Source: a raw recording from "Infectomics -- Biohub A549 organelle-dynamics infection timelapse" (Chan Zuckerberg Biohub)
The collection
Live A549 human lung adenocarcinoma cells carrying fluorescent reporters are filmed on Mantis, a combined label-free and light-sheet microscope, to follow organelles over time with and without virus. With this marker there are 45 dengue fields (five wells) and 9 uninfected control fields (one well). Fields of one well can overlap, so they are not independent replicates.

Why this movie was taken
It is one of the dengue fields (MOI 5), not chosen for what it shows, and may be uneventful. Left panel: fluorescence, green = TOMM20 (mitochondria), magenta = pAL40 (viral infection reporter). From general knowledge, not the record, flavivirus sensors of this kind are anchored in the endoplasmic reticulum and move into the nucleus once the viral protease cuts them. Right panel: label-free phase of the same field, one plane. There are 67 frames, 30 min apart, 4 to 37 h after infection (taking the archive's hours post perturbation as the first frame); 0.227 µm per pixel. Fluorescence is a projection that may miss part of the cells' depth, shown at gamma 0.7 with fixed contrast; the brightest parts can saturate. Bleaching, drift and focus are uncorrected.

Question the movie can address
How do the reporter's location and brightness, the mitochondria and the cells' shape and number behave over this period, and does this differ between cells?

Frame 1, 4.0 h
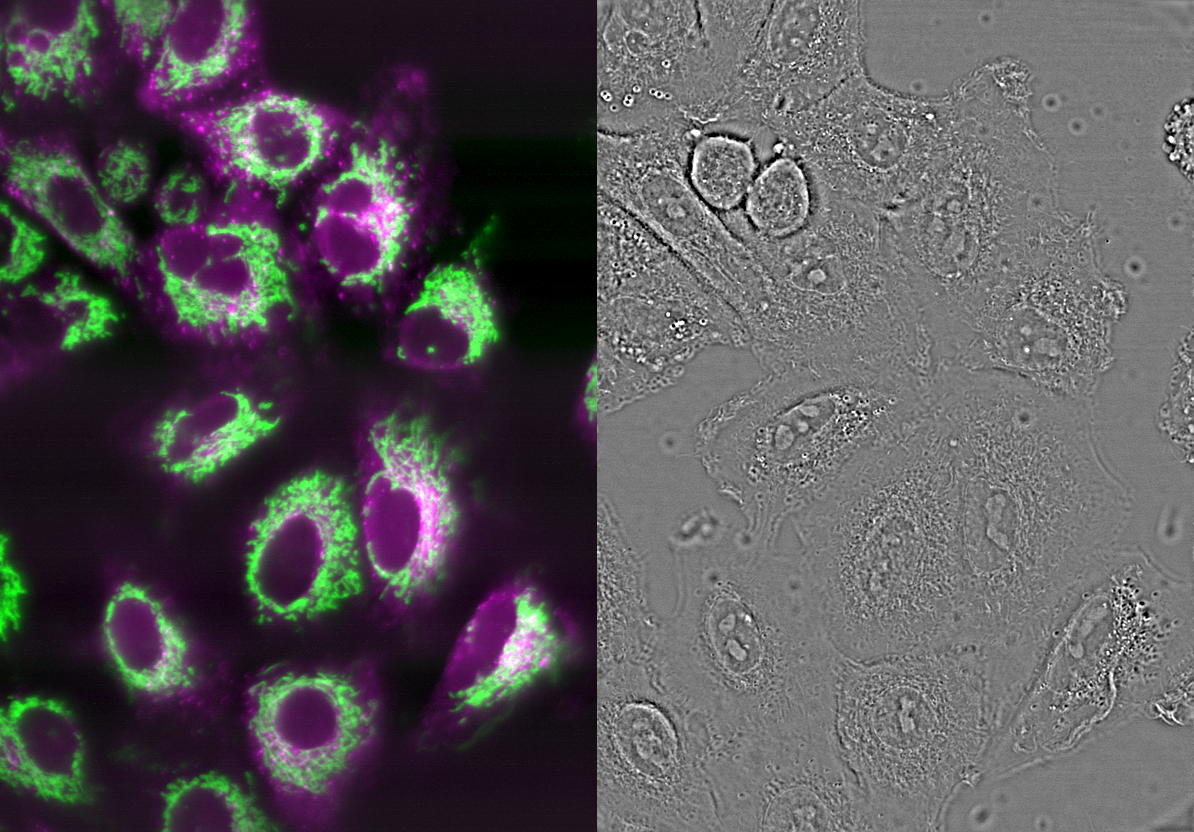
These A549 lung carcinoma cells are filmed early in a dengue infection, while most remain flat, spread and attached. In other work, dengue RNA is translated at the endoplasmic reticulum (ER), where the NS2B-NS3 protease cuts the viral polyprotein and the virus remodels the membranes for replication. If pAL40 works like other ER-anchored sensors, that protease would release its fluorescent part to the nucleus, so a rising nuclear signal over the cytoplasm would report infection cell by cell. In one such sensor, movement to the nucleus began about 8 h after infection [PMC9640912]. TOMM20, in the outer mitochondrial membrane, shows whether the neighbouring mitochondria keep their network as infection proceeds.

For now the mitochondria form dense threads and short rods around each nucleus, often heaped on one side, probably around the microtubule-organising centre. pAL40 is strongest in the perinuclear cytoplasm among the mitochondria, as expected for ER, with bright puncta in most cells, perhaps vesicles. Nuclei are dimmer, at roughly half the cytoplasmic level, with nucleoli visible in phase. Uninfected fields show the same pattern, so this is the baseline of uncut or leaked reporter and out-of-focus light, and change over time will matter more than nuclear signal itself. Two touching round cells are perhaps daughters of a recent division; the next frames should show whether they spread.

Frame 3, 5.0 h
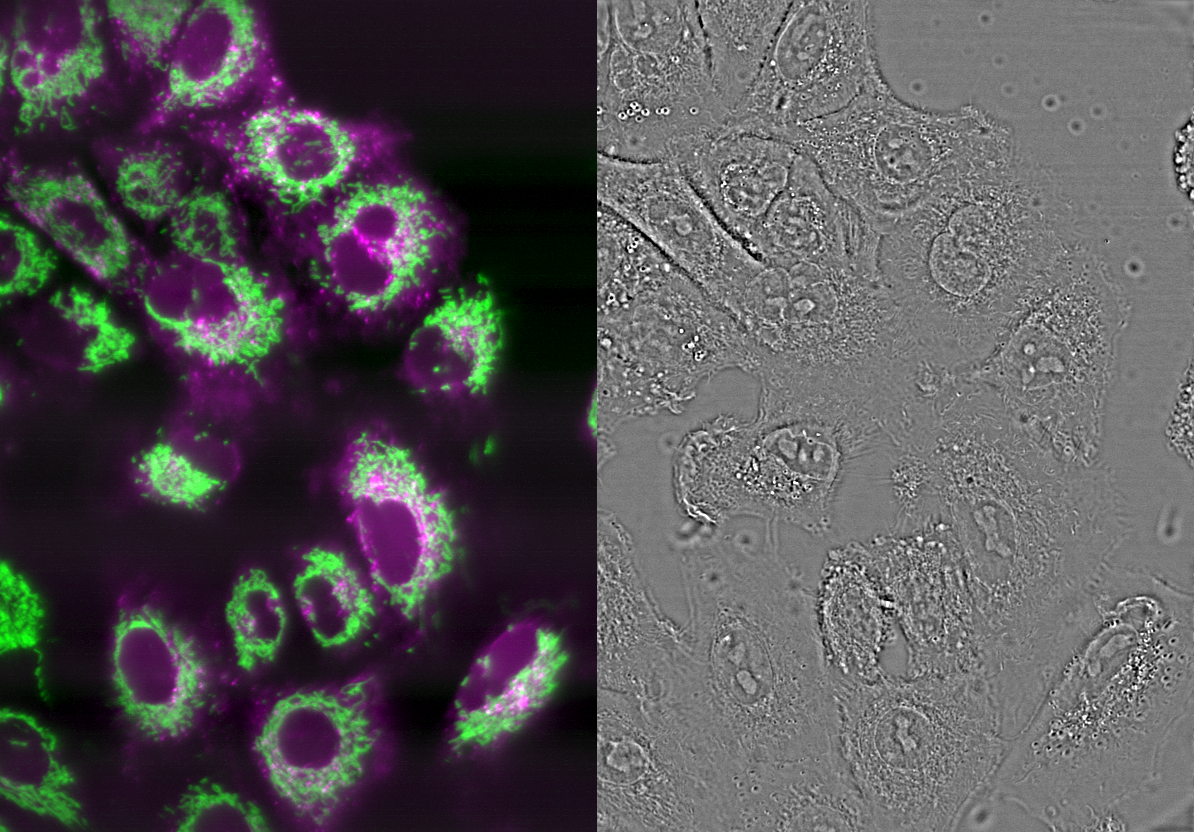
The A549 cells are still cycling, and one central cell has gone from flat interphase to two daughters within an hour. At 4.5 h it had rounded up, lost its nuclear outline, and broken its mitochondrial network into short pieces around a dark central region, presumably the condensed chromosomes. By 5.0 h two smaller cells lie side by side, each with its own ring of mitochondria. In other cells, mitotic kinases drive mitochondrial fission so that both daughters inherit a share, so this fragmentation need not be viral damage. The earlier round pair has flattened and regained nucleoli, supporting recent division.

The dividing cell lost its even nuclear pAL40 signal while rounded, which suggests a real nuclear pool, dispersed at envelope breakdown, and makes out-of-focus light less likely as the sole explanation. Elsewhere, nuclear pAL40 shows no clear rise, so there is no evidence yet of viral cleavage. One neighbour gathered its mitochondria beside its nucleus as it changed shape, probably while migrating.

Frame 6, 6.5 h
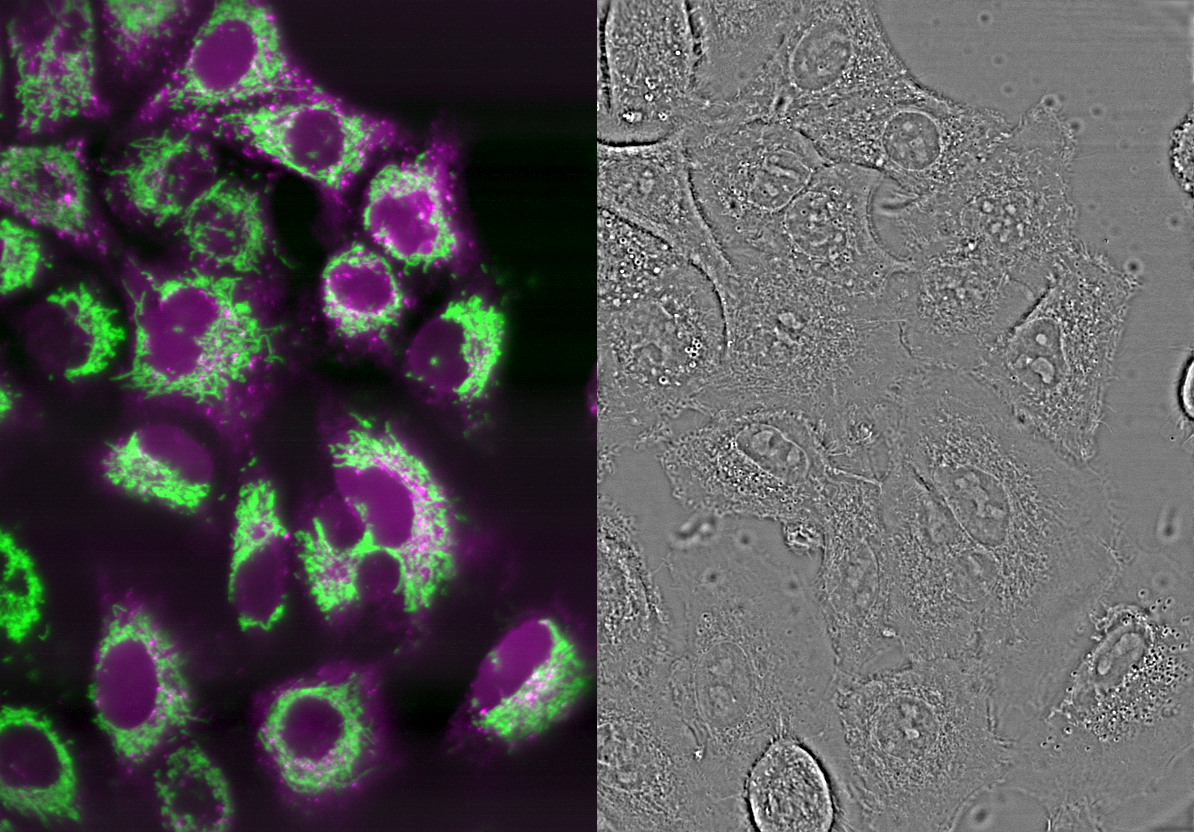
A second A549 cell has completed mitosis, so the cell cycle still runs in this dengue-exposed field. By 5.5 h the cell beside the open area had rounded, held to the substrate by retraction fibres, with short mitochondrial pieces around a dark, presumably chromosomal, centre. At 6.0 h its daughters were already separating and flattening, and by 6.5 h each has mitochondria ringing a reformed nucleus. pAL40 was excluded from the chromosome region and is now back in both nuclei within about an hour. That fits re-import of a soluble, nuclear-targeted pool once the envelope reseals, so nuclear signal in new daughters need not mean fresh protease cleavage.

The earlier daughters have spread and rebuilt networks; one appears to have two nuclear lobes with mitochondria between them, either a folded nucleus, mitochondria lying across a single nucleus, or unequal reassembly. A cell at the lower edge has rounded with scattered mitochondria around a centre that lacks pAL40, probably in mitosis.

In several non-dividing cells the contrast between nucleus and cytoplasm is narrowing: the cytoplasm, about twice as bright as the nucleus at 4 h, is now nearly level with it in some. Cytoplasmic loss, partly bleaching, contributes, but nuclear pAL40 also edges up in the uppermost cell, so cleavage may be beginning.

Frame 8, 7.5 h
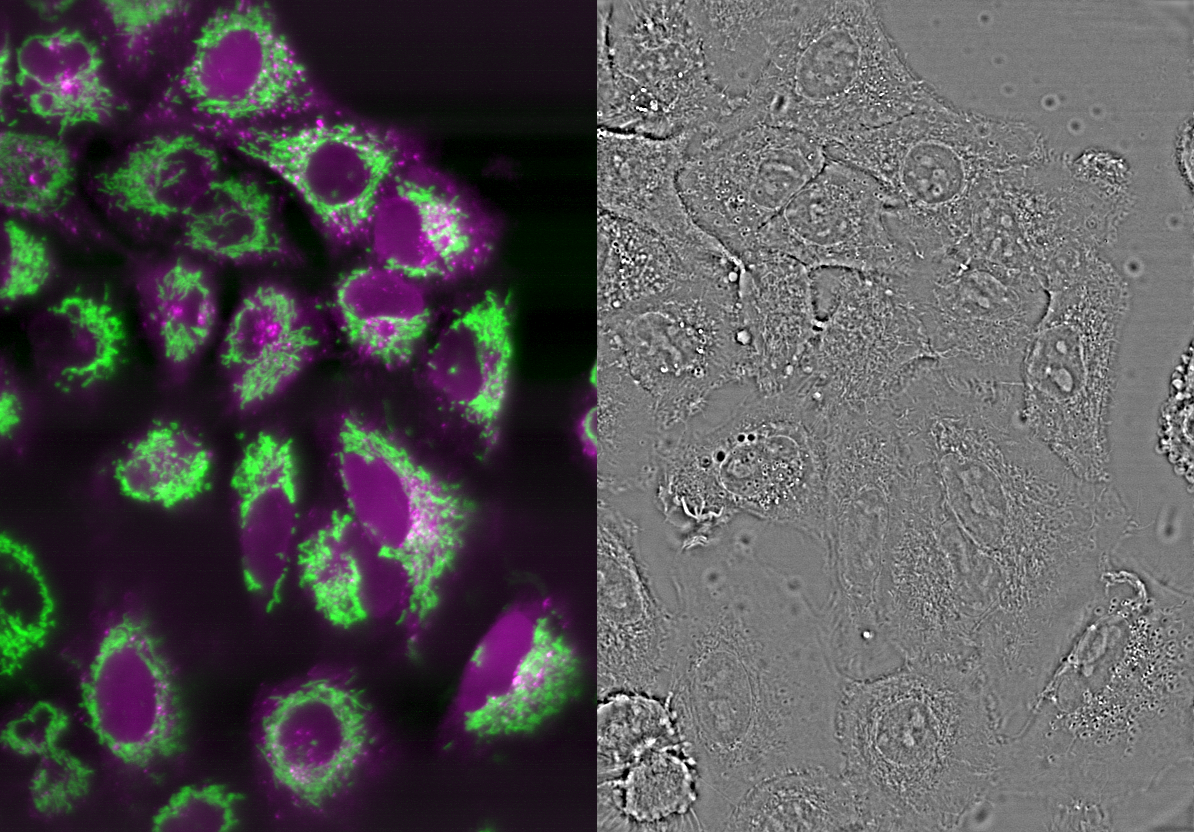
The A549 cells are still dividing: a central cell that was flat at 6.5 h rounded up on retraction fibres by 7.0 h, its dense central material presumably condensed chromosomes, and by 7.5 h it has two spreading daughters. Its mitochondria encircled the chromosome region and were shared between both. pAL40 left that region; it now forms bright spots near each daughter's centre, with weak nuclear signal. Endosomes or Golgi gathered at the centrosome, or reassembling ER, could explain this, with nuclear re-import lagging. The older daughters have regained nuclear pAL40 and shifted mitochondria to one side, repolarising. A pair of rounded cells at the lower-left edge is probably another division. The lower-edge cell re-flattened with no sister in view, which could lie beyond the edge.

A cell left of centre behaves differently: it contracts, ruffles and gains vacuoles while its mitochondria shorten and spread over a nucleus still outlined in phase. Retraction, macropinocytosis or stress fits better than mitosis.

Some non-dividing cells now cross a threshold: in the uppermost, lower-right and lower-left cells, nuclear pAL40 edges up as the cytoplasm fades, and the nucleus becomes brighter than the perinuclear zone. That is the change expected when an ER-anchored sensor is first cut. The open-area and bottom cells have not yet made it.

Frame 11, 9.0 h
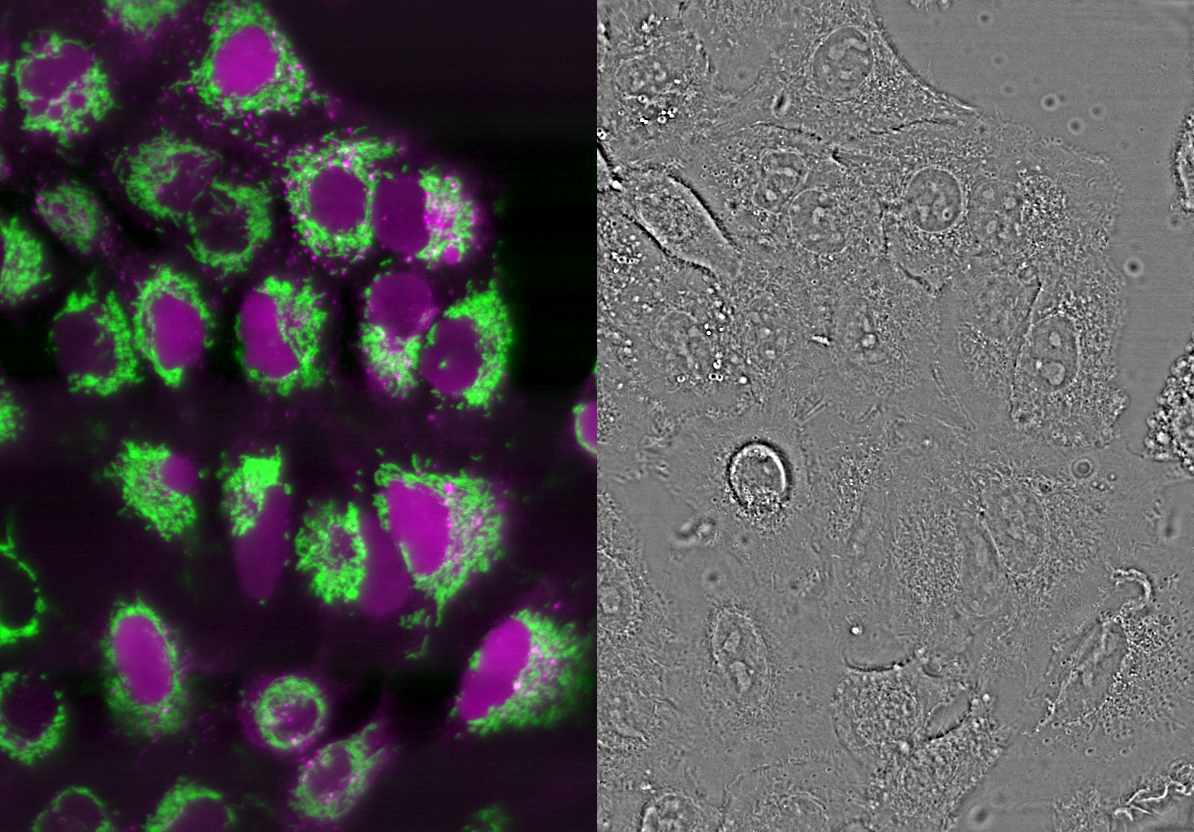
Several non-dividing A549 cells are moving pAL40 into the nucleus. From 8.0 to 9.0 h, nuclear signal strengthens in the uppermost cell, the large central cell, and cells near the lower-left and lower-right, while several neighbours stay dim. Perinuclear pAL40 falls over the same hour in the uppermost cell and has been falling since 4 h in the others, so their nuclei now outshine the cytoplasm about two- to threefold. That unevenness argues against a field-wide brightness change, and loss outside the nucleus argues against growing reporter expression alone. Early protease cleavage is therefore the likelier reading. Mitochondria in these cells remain networked.

Division continues: a lower cell, flat at 8.0 h, rounds on retraction fibres by 8.5 h and has two daughters by 9.0 h. The central daughters lose their bright pAL40 spots as nuclear signal returns by 8.0 h and then strengthens, supporting delayed re-import. The lower-left pair has spread, supporting my division reading. A cell cut by the left edge also rounds at 8.5 h and re-spreads by 9.0 h, perhaps another mitosis.

The contracted cell left of centre partly re-spread, then rounded into a refractile dome. It keeps nuclear pAL40 and does not divide, so detachment or stress still fits better than mitosis.

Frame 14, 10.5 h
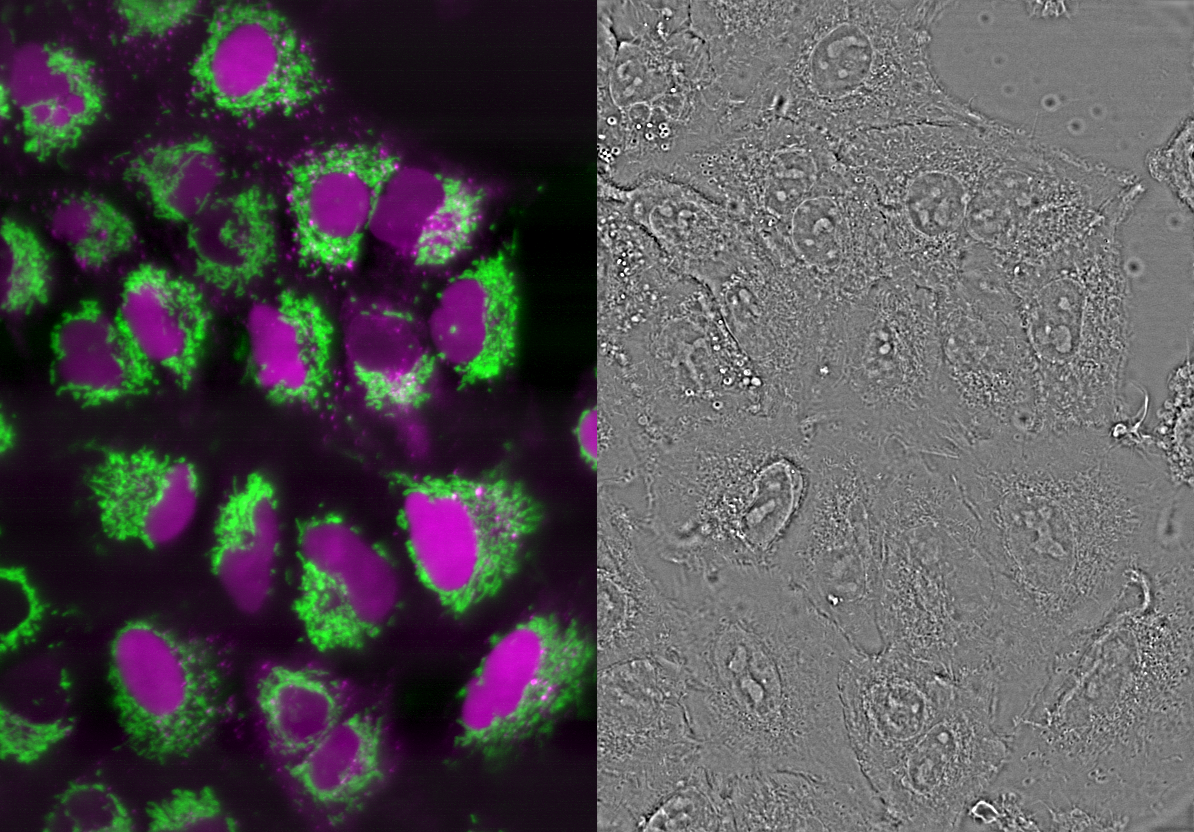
Most non-dividing A549 cells are now building up nuclear pAL40 at different rates. The large central cell brightens stepwise at each time point, and the lower-right, lower-left and upper-central cells also strengthen, while the paired cells above centre stay comparatively dim. The open-area cell, which lagged, doubles its nuclear signal between 9.0 and 10.5 h. Perinuclear pAL40 declines as nuclei gain, and in these cells the nucleus now exceeds the cytoplasm about three- to fivefold. Bleaching probably adds to the cytoplasmic loss, since that signal also fades in uninfected fields, but nuclei there do not gain. A rise sustained across frames in non-dividing cells, matched by loss outside, is what NS2B-NS3 cleavage with nuclear import predicts. In another ER-anchored sensor, translocation began around 8 h and reached half-maximum near 14 h [PMC9640912]. Their mitochondria stay threaded and spread, so the network has not visibly collapsed.

One cell right of centre goes the other way: its nuclear signal fades as its mitochondria form a crescent on one side, perhaps as it flattens or shifts depth.

The lower daughters regain nuclear outlines and nucleoli, and pAL40 returns unequally, consistent with re-import after mitosis. The rounded cell left of centre relaxes from a dome into an elongated, partly spread cell, so its rounding was reversible, which weakens my detachment reading.

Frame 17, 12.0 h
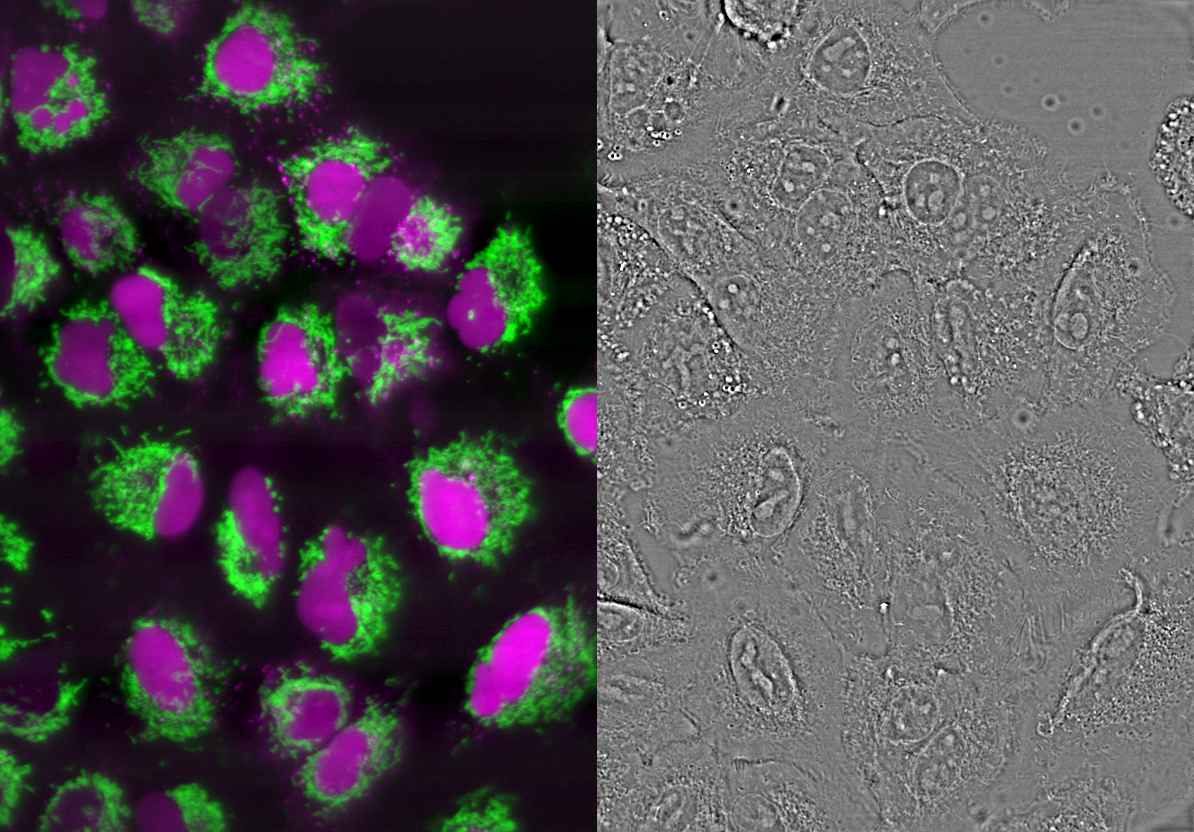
The A549 cells keep loading pAL40 into their nuclei while they reposition mitochondria and nuclei. The upper-central cell gains about 40% in nuclear signal between 10.5 and 12.0 h, the open-area and lower-right cells also strengthen, and the large central cell still rises, more slowly. By 12.0 h these nuclei outshine their cytoplasm about five- to ninefold, so the shift is spreading across the field and not confined to an early few. The dim cell right of centre lags: its nucleus is no brighter than its cytoplasm, and pAL40 puncta persist among its mitochondria. Later infection or weaker protease activity could explain it.

In the lower-central cell, the mitochondrial mass swings around the nucleus, from lower left to below it and then to the right, while the nucleus becomes indented beside it. Its left-hand neighbour also shifts its mitochondria, from above the nucleus to its lower side. Motor transport or centrosome movement during repolarisation could do this within 1.5 h; TOMM20 remains in threads and rods.

Both lower daughters keep regaining nuclear pAL40, consistent with post-mitotic import continuing alongside any cleavage. A cell cut by the left edge rounds at 11.0 h, then flattened cell edges appear there, probably another division. A rounded cell appears at the top edge by 12.0 h, so the field still shows no widespread cell loss.

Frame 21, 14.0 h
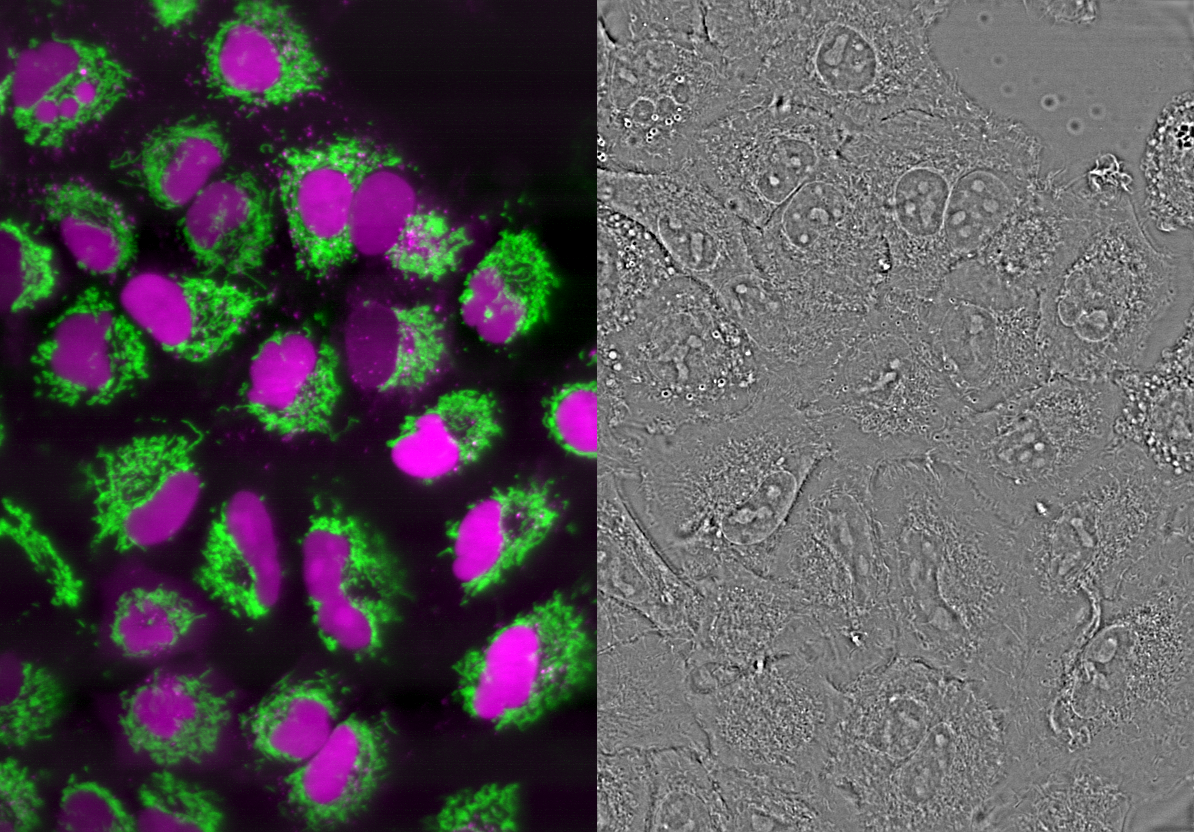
A549 cells with abundant nuclear pAL40 can still divide, and they pass that reporter to both daughters. One of the brightest cells, right of centre, is flat at 12.0 h and rounded on retraction fibres at 12.5 h, with fragmented mitochondria and pAL40 spread through its cytoplasm as haze and puncta. By 13.0 h its two daughters already have bright nuclei, which brighten further by 13.5 h. Recovery this fast fits re-import of an inherited soluble pool better than new synthesis or cleavage. If nuclear pAL40 reports cleavage, productive early infection has not stopped this cell cycling. Absolute brightness also depends on how much reporter a cell makes, so nuclear signal relative to cytoplasm is the safer readout.

A lower-left cell follows: it rounds at 13.5 h and has two spreading daughters by 14.0 h, their nuclear signal still weak amid cytoplasmic haze, as expected before re-import finishes.

The lower-central cell's indented nucleus lengthens and narrows into two connected lobes without rounding, probably deformed by its spreading shape or by cytoskeletal forces. Nuclear pAL40 still climbs in the upper-central cell, while the uppermost and open-area cells level off, and the dim neighbour right of centre still lags. TOMM20 networks persist, and I see no widespread cell loss.

